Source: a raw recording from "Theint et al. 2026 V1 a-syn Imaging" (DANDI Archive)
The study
Thy1-jRGECO1a mice were injected in primary visual cortex (V1) with alpha-synuclein pre-formed fibrils, which seed aggregates, or a control solution, and imaged awake through a cranial window over the following months, as a model of Lewy body dementia. The file does not say which injection this mouse received.

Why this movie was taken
It is one of many recordings made to compare spontaneous and visually evoked activity over time. The mouse is awake and head-fixed, 5 months after injection; upper layers of V1 are imaged in one plane. jRGECO1a brightens in neurons and their processes when they fire; it does not show aggregates. Left: fluorescence, fixed contrast. Right: dF/F in the same field, against each pixel's 30th percentile in this clip, 0% black to +90% white; faint flickering grain is photon noise. Gratings in one of 8 directions were shown to the opposite eye for 1 s, with 3 s of gray between; onset times and directions are not in the file. The clip is a 59.6 s excerpt, 150 frames 0.4 s apart, each averaging 4 raw frames (10 Hz). Pixels 1.1 µm. In-plane motion was rigidly aligned; motion in depth remains.

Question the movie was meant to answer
Which cells or processes change brightness while gratings are being shown, when, and how strongly?

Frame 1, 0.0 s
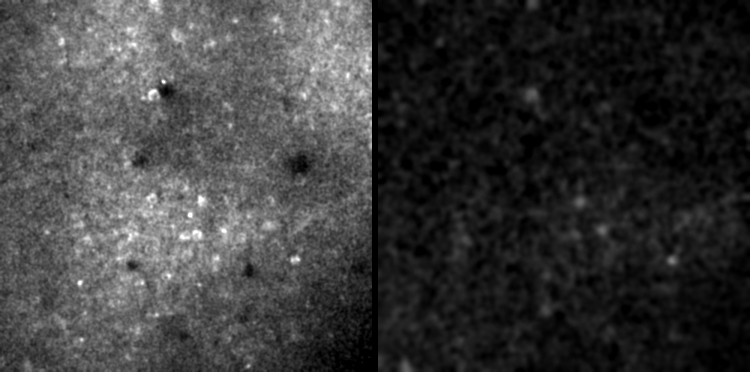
This is a patch of upper-layer visual cortex in an awake mouse, where excitatory neurons are embedded in neuropil, the dense mesh of dendrites and axons. In Thy1-jRGECO1a lines the sensor is mainly in pyramidal neurons (PMC6181368). Spikes open voltage-gated calcium channels, and the sensor brightens as it binds calcium. In V1 of these lines the response falls by half within about 0.1-0.2 s of its last peak (PMC6181368), so one 0.4 s frame is long enough for most of a signal to clear. In V1, many neurons prefer particular grating orientations or directions, so each stimulus should recruit a different subset, while arousal and running can change activity without any stimulus. The study asks whether seeded alpha-synuclein alters this activity; this clip alone cannot say, since the injection is unknown.

Neuropil gives the diffuse glow, and the dark round gaps are probably blood vessels, which lack the sensor. The ring-like bodies, about 11 µm across, are probably somata with sensor excluded from the nucleus. The smaller bright puncta could be sensor accumulated in lysosomes, known for jRGECO1a (PMC4846379), so resting brightness does not mean firing.

The network is weakly active: a few bodies are raised by 30-40%, including one beside the upper vessel and several in the central to lower group, and the neuropil is slightly raised across the field. These may be low-level firing or decaying calcium. One frame cannot tell whether a grating is on.

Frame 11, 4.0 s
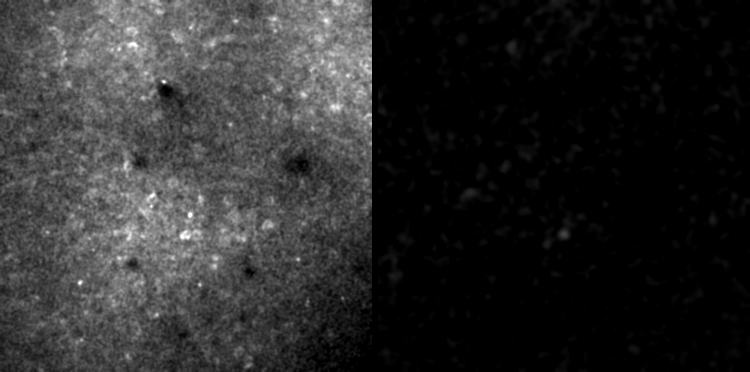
Single neurons fire briefly, a few at a time, and different cells take over within a second. The strongest early transients come at 0.4 s, in a soma at the top of the central group (about +64%) and in a body beyond the lower-right vessel (+58%). The ring-like soma beside the upper vessel is raised by about 40% at 0.4 and 0.8 s and has largely faded by 1.2 s, when a body near the right-hand vessel and one at the right edge are brightest; both are weak by 2.0 s. In the upper part one cell peaks at 2.4 s (+60%) and is joined by others at 2.8 s, followed by one just below the upper vessel at 3.2 s. Such short transients, while neighbours hold steady, fit calcium entering during a few spikes and then being cleared. Lysosomal sensor would not change like this.

With a 4 s stimulus cycle, about one grating should begin within this interval. The 2.4-2.8 s group could be its response, but without onset times spontaneous firing fits equally well.

The neuropil rises slightly at 2.8 s and then sinks over three frames to about 5% below its average by 4.0 s. The vessel-side ring and the constant bright puncta stay in place, so shared activity in axons and dendrites has probably fallen; a shift of the plane in depth is a poor explanation.

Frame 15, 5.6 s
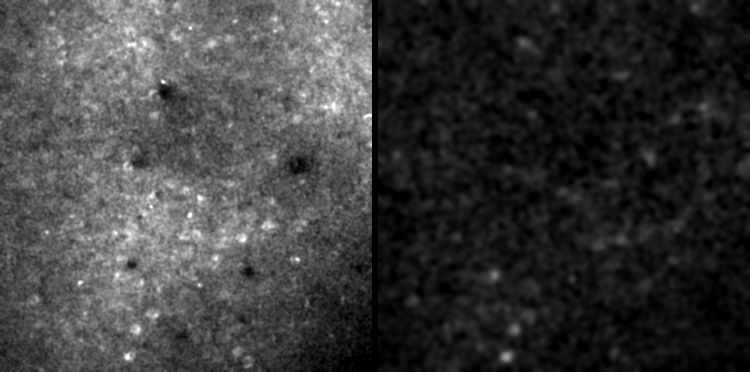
Activity comes back locally after the quiet moment, as a few neurons fire again. Through 4.4 s only one body in the central group stays weakly raised, and it is lost by 4.8 s. At 5.2 s two ring-like bodies low in the field brighten and are still rising at 5.6 s, when a third joins near the lower-left vessel, each reaching roughly half the dF/F scale (38-51%). Their staggered rise fits calcium building up over several spikes.

The neuropil also rises across the field, from about 3% below its average at 4.8 s to 5% above it at 5.6 s. The constant puncta and resting cell outlines are unchanged, so this is probably shared synaptic input or arousal acting on many axons and dendrites, with little contribution from motion in depth. The field-wide rise is small beside the single-cell transients, as expected when each dendrite or axon in the mesh carries only part of the shared drive.

The 2.4-2.8 s and 5.2 s onsets are less than 3 s apart, shorter than the gray period, so at most one is likely to be a response to the start of a grating.

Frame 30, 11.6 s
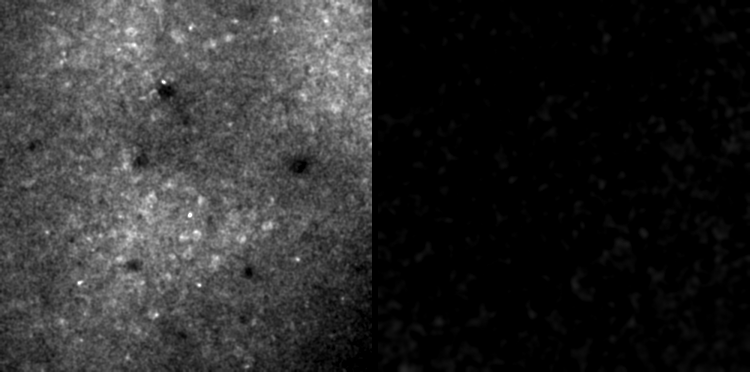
Neurons now produce the strongest transients so far, probably from bursts of spikes that load them with calcium. The earlier low group has faded by 6.4 s, and after a small neuropil lift at 7.2 s a soma at the lower edge saturates the +90% scale at 8.4 s, with one clear weaker companion. It fades through 9.6 s and rises again briefly at 10.0 s. Meanwhile a soma below the right-hand vessel climbs from 9.2 s and saturates at 9.6 s, together with one near the left edge; a body near the top margin reaches about half scale. A faint line runs from the soma below the vessel, probably its dendrite sharing the calcium rise. By 10.4 s these have returned close to baseline.

The neuropil is raised through this whole episode, most strongly at 9.6 s, about 8% above its average, so scattered cells fire on top of shared activity. The lower-edge burst begins 3.2 s after the 5.2 s onset, near but not exactly one stimulus cycle. Without onset times, spontaneous firing remains possible.

By 11.6 s the neuropil has fallen about 6% below its average, having been near it at 11.2 s. The puncta and cell outlines stay the same, so the mesh has probably become quiet, as input or arousal wanes.

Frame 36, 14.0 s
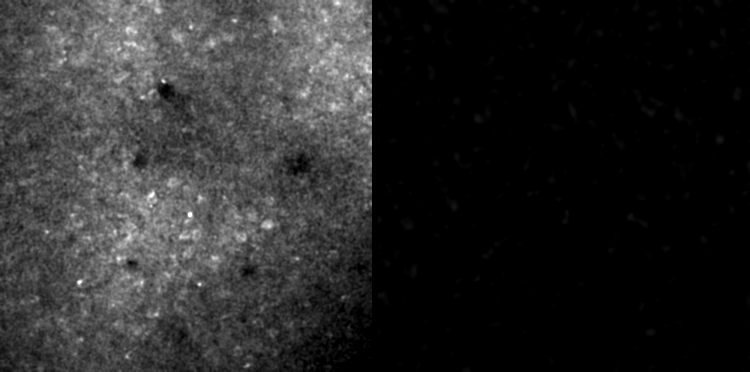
Few neurons fire strongly here; the main change is a brief rise shared across the neuropil. It climbs from 12.0 to 12.4 s, when it stands about 10% above its level at 11.6 s, persists at 12.8 s and is gone by 13.2 s. Many axons and dendrites were probably active together, through visual input or an arousal change. At 12.8 s a few bodies, mostly in the upper part, stand slightly above this background, perhaps from a few spikes, but none approaches the 9.6 s transients.

The near-uniform loss within one 0.4 s frame is no faster than this sensor allows, since its signal in these mouse lines halves in 0.1-0.2 s (PMC6181368). The constant puncta keep their brightness through the drop, so fading activity explains it better than a move of the imaging plane.

The 12.4 s rise comes 4.0 s after the lower-edge burst at 8.4 s, as successive gratings could produce, though a single interval proves nothing. From 13.2 to 14.0 s the field stays well below its average, with no clear new transient, so the local network is quiet.

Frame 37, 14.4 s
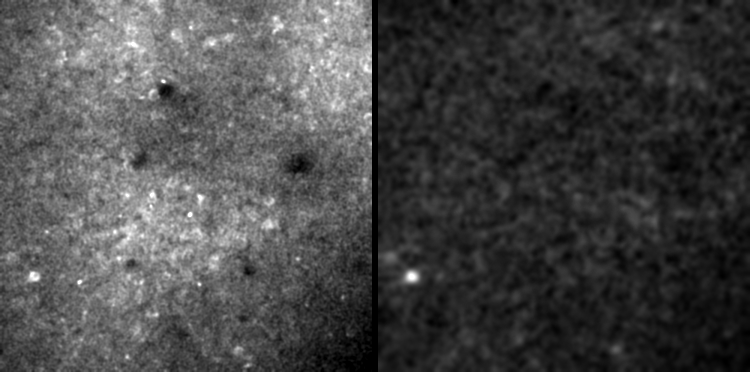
The neuropil surges across the whole field while one neuron fires a burst. The mesh goes from about 7% below its average at 14.0 s to 11% above it at 14.4 s, a larger and faster shared rise than at 12.4 s. Resting puncta and cell outlines stay as they were, so many axons and dendrites have probably become active together within 0.4 s, through visual input or a sudden change in arousal.

On top of this, the soma near the left edge that fired at 9.6 s goes from baseline to near the top of the +90% scale in the same frame. Calcium entry during several closely spaced spikes could load jRGECO1a this fast. A fainter body just beside it, nearer the edge, reaches about 37%, while other cells rise little beyond the mesh around them. A strong shared input therefore brings only one cell to a full burst, perhaps because the others are inhibited or receive too little of it.

This surge comes 2.0 s after the rise at 12.4 s. Gratings begin 4 s apart, so the two cannot both be responses to a grating onset; one may be spontaneous or linked to the grating ending.

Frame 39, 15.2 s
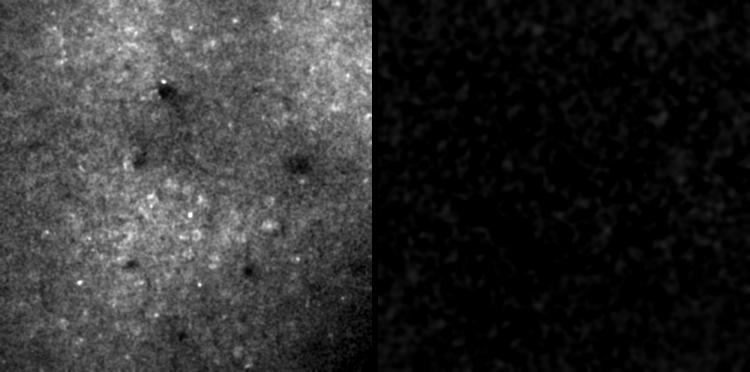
The burst in the left-edge neuron is ending as calcium is pumped out and jRGECO1a releases it. Its dF/F falls from the top of the scale to roughly half by 14.8 s and is lost in the background by 15.2 s. This fits the fast unbinding of the sensor, perhaps with a few further spikes slowing the fall.

As this cell fades, a soma at the top of the central group brightens to about half scale at 14.8 s, with a ring-like neighbour below it rising weakly. A few spikes in each could explain this. Strong activity thus passes between scattered cells rather than recruiting the local network together, and no grating response can be assigned.

The neuropil surge fades with them, in two steps: it is about 4% above its average at 14.8 s and 3% below it at 15.2 s. The central rings and the constant puncta remain visible in the same places, so this is probably the real decline of shared activity rather than a change of depth. The fall is field-wide, so the synaptic drive or arousal behind the surge has probably ended.

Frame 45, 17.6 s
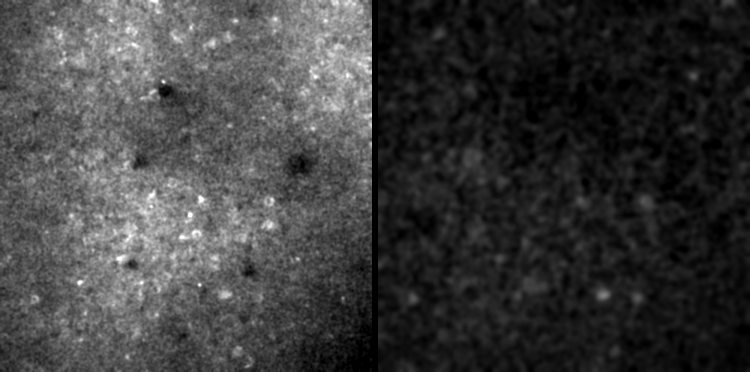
A few neurons resume firing one after another, followed by activity shared across the neuropil. The mesh sinks to about 8% below its average at 15.6 s. An upper-left body brightens at 16.0 s and is weaker by 16.4 s. At 16.8 s the ring-like soma below the right-hand vessel rises; it peaks at about 39% at 17.2 s and dims by 17.6 s, as expected when calcium is cleared after a few spikes. Another body, just below the lower-right vessel, builds to 17.6 s, reaching roughly half the dF/F scale and suggesting repeated spikes, while the lower-edge soma is raised mainly at 17.2 s.

The neuropil climbs from about 4% below its average at 16.8 s to 5% above it at 17.6 s. It does so over two frames and across the whole field, with resting structure unchanged, so shared synaptic input or arousal probably drives it. The first cell leads this lift by one frame.

The 17.2 s activity includes two somata, at the lower edge and below the right-hand vessel, that burst between 8.4 and 9.6 s. Gratings four seconds apart could bring back the same cells after two cycles, but the interval is not exact and spontaneous firing remains possible.

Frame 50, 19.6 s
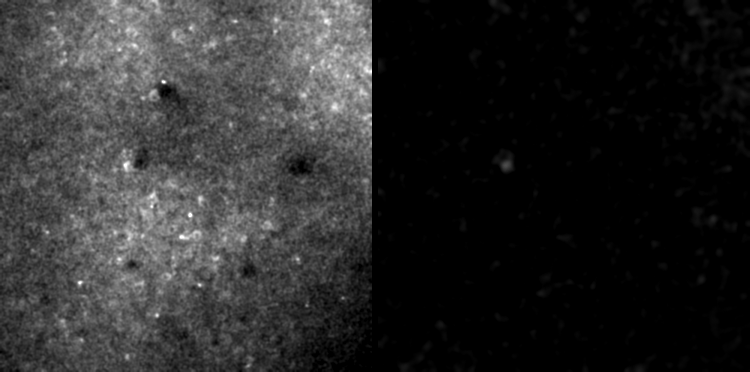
The shared activity is dying away, probably as synaptic drive or arousal falls and axons and dendrites clear their calcium. The neuropil is still about 5% above its average at 18.0 s and sinks through 18.4 s to just below it at 18.8 s. This is slower than the sensor itself needs, so the drive probably tapers off rather than stopping at once. The body below the lower-right vessel fades by 18.0 s, while the soma at the top of the central group peaks at about half scale and is lost by 18.8 s. Another, above the right-hand vessel, is raised at 18.4 s. A few spikes in each would suffice.

A soma beside the middle vessel then stays weakly raised from 18.8 to 19.6 s while the rest of the field falls, the last step taking the neuropil to about 7% below its average. Resting cells and puncta keep their outlines, so this probably is sustained low-rate firing in one neuron while the mesh around it becomes quiet.

If activity from 16.8 s marked a grating response, this late rise falls in the gray period.

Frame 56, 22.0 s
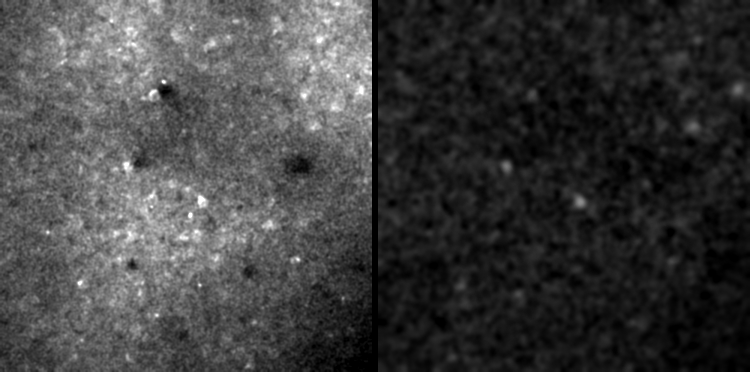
Two rises shared across the neuropil occur here, a brief one and a longer one, probably from synaptic drive or arousal, with only a few neurons firing above them. The mesh lifts at 20.0 s from about 7% below its average to 2% above it and drops again by 20.4 s. In that single frame the soma beside the middle vessel is still raised and the vessel-side ring, an upper-left body and one at lower left reach about 30%. The fast sensor allows such a short event, and the puncta and cell outlines do not change, so a brief volley of input is a better reading than motion in depth. The middle-vessel cell, raised since 18.8 s, fits a neuron kept firing at a low rate.

From 20.8 s the neuropil climbs again and stays raised to 22.0 s, when it is about 6% above its average. One body in the left half brightens modestly at 21.2 s and another at 21.6 s. At 22.0 s the soma at the top of the central group reaches half the dF/F scale, fainter ones appear near the right edge, and the middle-vessel soma returns. A few spikes in each would suffice.

The climb to 21.2 s comes 4.0 s after the one at 17.2 s, as successive gratings could produce, but without stimulus times this remains unproven.

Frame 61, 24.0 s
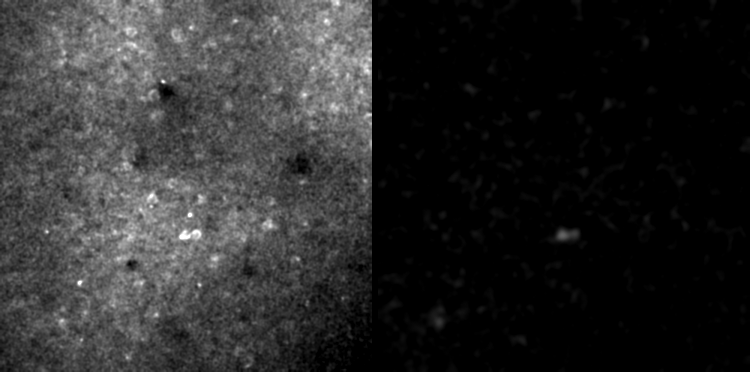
Two adjoining bodies in the central group, probably neighbouring somata with sensor excluded from their nuclei, fire as the shared neuropil rise dies away. Both lie faintly visible beforehand, the left one lifts at 23.2 s, and both are moderately raised at 23.6 s. They stay so at 24.0 s, when the neuropil has sunk to about 5% below its average and almost no other cell stands out. A few spikes each, perhaps from shared input, could explain this. Because both are seen at rest in the same place, their rise is probably calcium and not a body coming into focus.

Before that, activity changes hands quickly. The central soma raised at 22.0 s fades as its neighbour and an upper-left body brighten at 22.4 s, the latter to about half scale, and nearly all are weak by 22.8 s. The soma beside the middle vessel is raised at 23.2 s and gone by 23.6 s. A body near the lower-left margin stays weakly raised from 22.8 s.

If 20.8 s marked a grating response, the pair's rise falls in the gray period, favouring spontaneous firing.

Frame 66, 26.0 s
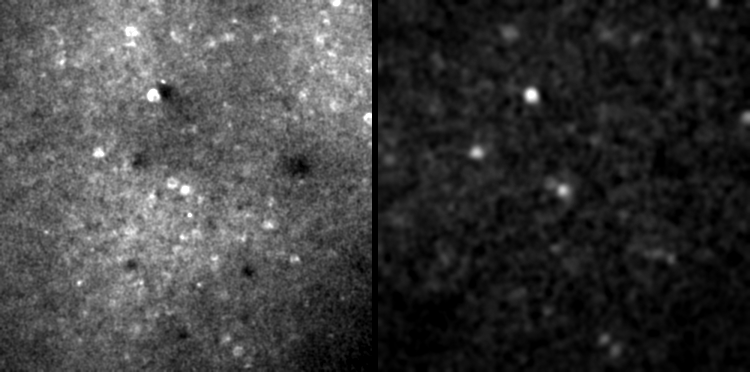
Several scattered neurons fire in close succession after a quiet moment, the broadest strong recruitment so far. At 24.4 s the central pair has lost its signal and dF/F is near or below baseline almost everywhere. The soma near the lower margin rises at 24.8 s, peaks at about 64% at 25.6 s and fades by 26.0 s. At 25.6 s a body just above the central pair is strongly raised and the ring-like soma beside the upper vessel reaches about half scale. By 26.0 s the latter is near saturation, a cell in the left half has joined at about 69%, and one at the right edge at about half scale. Bursts loading each cell with calcium at slightly different times could explain this.

The neuropil climbs more gradually, from about 4% below its average at 24.4 s to 6% above it at 26.0 s, and resting structures stay in place, so depth motion is a poor explanation.

The 24.8 s onset extends the 4 s spacing from 16.8 and 20.8 s, modestly strengthening the case for grating-driven activity, but stimulus timing is still needed; the strongest signals would come late in the grating or just after it.

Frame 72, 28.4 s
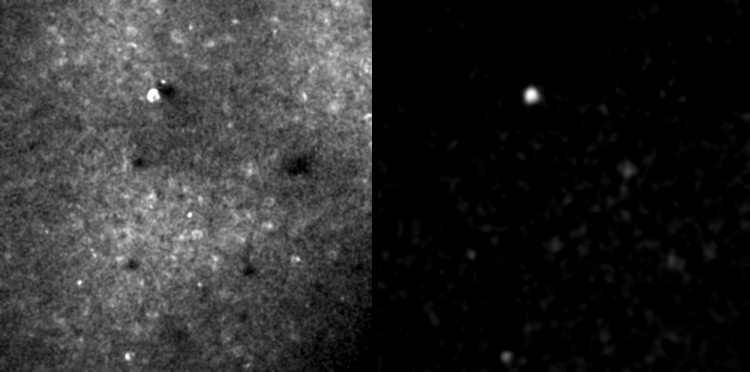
The neuron beside the upper vessel fires in two bouts, the second long, while activity elsewhere comes and goes. After its peak at 26.0 s its dF/F drops to 28% at 26.4 s and 17% at 26.8 s, then saturates from 27.2 to 28.0 s and is still about 86% at 28.4 s. Its ring stays visible through the dip, and a fall this fast is within reach of the sensor, whose signal halves in 0.1-0.2 s in these mice (PMC6181368). The cell therefore probably paused between bursts, and repeated spiking then kept its calcium high.

Other neurons fire during and after that pause. The left-hand soma saturates at 26.4 and 26.8 s and fades to about 37% by 27.2 s. One near the top and one in the left half reach over 60% at 26.4 to 26.8 s. A soma at the lower edge, farther left, is strong from 27.2 to 28.0 s and weak by 28.4 s.

The neuropil is about 7% above its average at 26.4 and 27.2-27.6 s, then falls to 5% below by 28.4 s, probably losing shared drive while the vessel-side neuron fires on. If 24.8 s marked a grating response, the sustained firing falls in gray.

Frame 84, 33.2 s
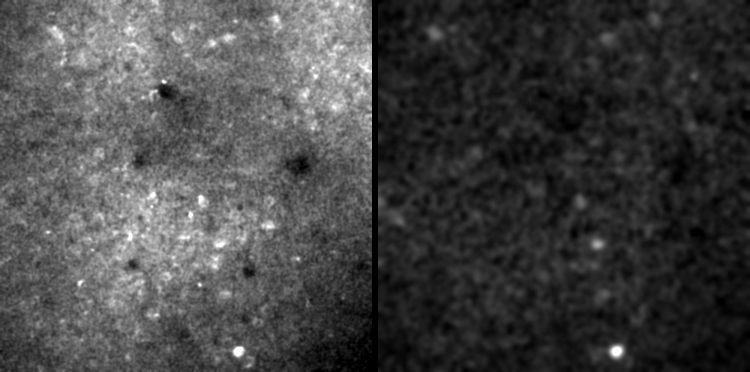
The neuron beside the upper vessel ends its prolonged firing, and after a lull other cells burst with a sharp rise in the neuropil. The first stays at or near saturation from 28.8 to 30.0 s, so repeated spiking probably kept renewing its calcium for nearly 3 s. Its dF/F then falls to about 59% at 30.4 s, 25% at 30.8 s and baseline by 31.6 s, while its resting ring remains visible. A body just below it, raised from 30.0 s, holds its signal to 31.2 s. Calcium clearance as the spiking stops explains these declines; the plane shows no sign of leaving the cells.

The neuropil lifts modestly at 31.2 s, then stays 4-5% below its average from 32.0 to 32.8 s. By 33.2 s it has jumped to about 10% above, probably through shared input or arousal. The lower-edge soma rises at 32.8 s and saturates at 33.2 s, one body in the central group reaches about 56% and another about 35%.

This onset falls at 32.8 s, where the 4 s spacing puts a grating; the 28.8 s slot brought no shared rise, so grating drive remains unproven.

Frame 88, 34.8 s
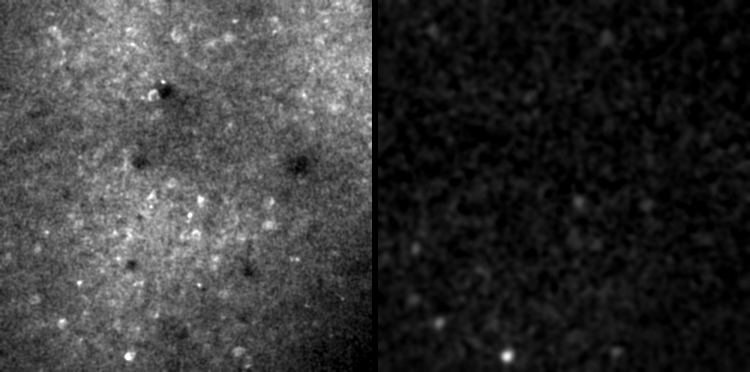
Three neurons burst in overlapping succession, and a fourth takes over as they quieten. The lower-edge soma stays saturated to 34.0 s, then falls to half scale by 34.4 s and to weak by 34.8 s. The soma at the top of the central group, at about 35% at 33.2 s, saturates at 33.6 and 34.0 s, is still about 84% at 34.4 s and drops to about 26% by 34.8 s; spikes probably continued until then, since the sensor clears faster than that plateau. The neuron beside the upper vessel peaks at 34.0 s at about 73% and is near baseline by 34.8 s. Resting outlines persist after the signals fall, so calcium clearance and not defocus ends them.

Another soma farther left along the lower edge rises from 34.0 s and is strong at 34.4 and 34.8 s, over 70%. Meanwhile the neuropil sinks from about 10% above its average at 33.2 s to 2% above it at 34.8 s, so shared input probably wanes while individual cells still fire.

If a grating began near 32.8 s, the central burst would start during it and the lower-left rise would come in gray; spontaneous firing remains possible for both.

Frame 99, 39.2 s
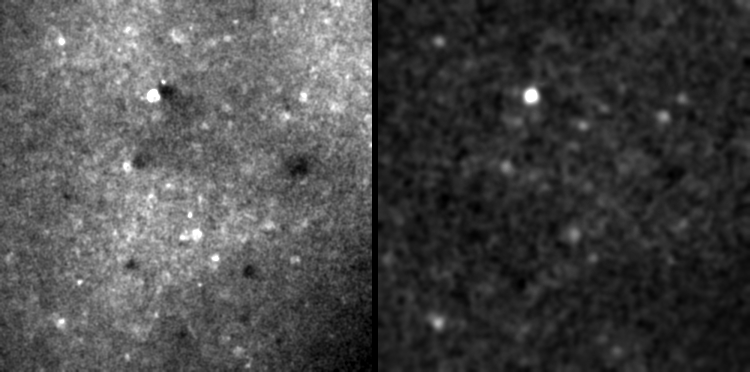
The neuron beside the upper vessel fires two separate bursts here, the first almost alone and the second as the whole neuropil becomes strongly active. After the mesh sinks to about 7% below its average at 36.0 s, this cell is raised by about 60% at 36.4 s, saturates at 36.8 s, is weak by 37.6 s, then climbs through 38.4 s to saturate again at 39.2 s. Its ring-like soma stays visible while dF/F is low, so calcium entry and clearance explain these swings.

The neuropil stays slightly below its average during the first burst but jumps to 7% above it at 38.4 s and reaches 12% at 39.2 s, the strongest shared rise so far. Shared input or arousal probably drives it. Scattered somata join at 39.2 s, including ones at lower left (about 60%), near the right-hand side (50%), beside the middle vessel (46%) and in the central group (43%), each well short of the vessel-side neuron.

The 4 s spacing puts an onset at 36.8 s; the first burst starts slightly early and the shared rise begins about 1.6 s after it, in gray, so neither fits a simple onset response.

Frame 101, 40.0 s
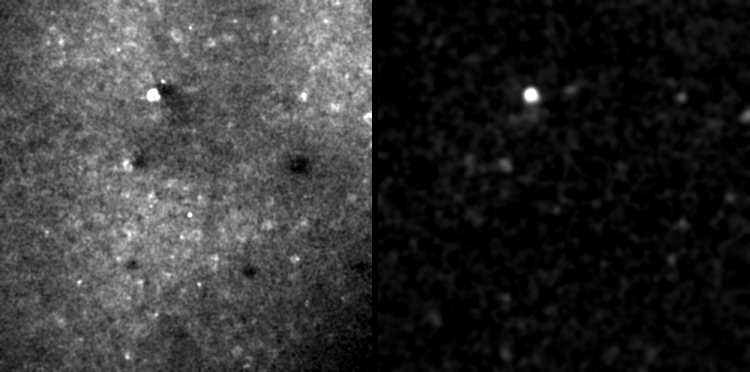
The neuron beside the upper vessel sustains its second burst while the strong shared activity around it ends. Its dF/F stays saturated from 39.2 to 40.0 s, so repeated spikes probably keep its calcium high, although saturation hides any rise or decay within the burst. Because it stays bright as the neuropil darkens, its signal cannot simply be bleed-through from the surrounding mesh.

The neuropil is still about 9% above its average at 39.6 s and returns to near it within one frame, at 40.0 s. The sensor clears that fast, and the central cells keep their resting outlines as their extra brightness goes, so the shared drive has probably stopped. The bright central soma dims by 39.6 s, and the lower-left body fades over both frames, as calcium is cleared. The middle-vessel soma remains weakly raised, one near the right-hand side peaks at 39.6 s, and one at the right edge is raised at 40.0 s, each probably through a few spikes.

The next onset on the 4 s spacing would be 40.8 s, so this sustained firing would fall in gray.

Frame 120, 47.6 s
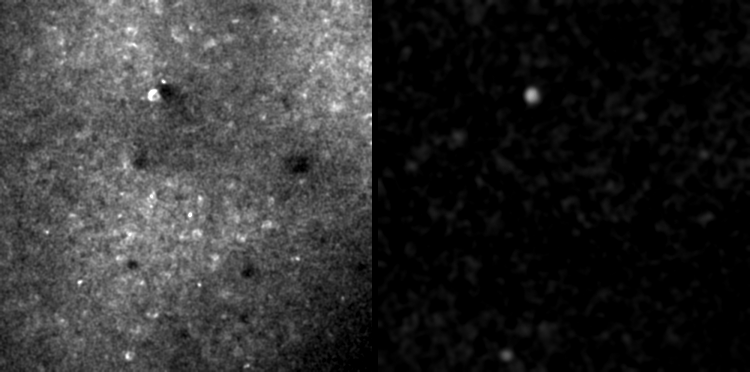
The neuron beside the upper vessel keeps firing in short separate bursts, while other cells fire weakly at different times. Its long burst ends by 40.8 s. It rises again to about 41% at 42.8 s, saturates at 44.8 s, fades through 45.2 and 45.6 s, is silent at 46.0-46.8 s and returns to about 60% at 47.2 and 47.6 s. Its ring is faint but present throughout, so spiking followed by calcium clearance makes these swings, and its quiet moments are real pauses.

Around it, a body low in the field is raised at 41.6 s, a lower-left one at 42.4 s, one at the right edge at 43.6 s and one of the central pair at 46.4 s, none beyond about half scale. The neuropil falls to about 11% below its average at 42.0 s and climbs to 5% above it at 42.8 s; it lifts again at 44.4 s and from 46.4 to 47.2 s, and is low at 47.6 s. Shared input or arousal probably drives these lifts.

The 42.8 and 46.4-47.2 s lifts are about 4 s apart, as successive gratings would produce, but the one at 44.4 s breaks that pattern. Each would begin 1.6-2.0 s after the 40.8 and 44.8 s slots, so a grating link depends on stimulus times.

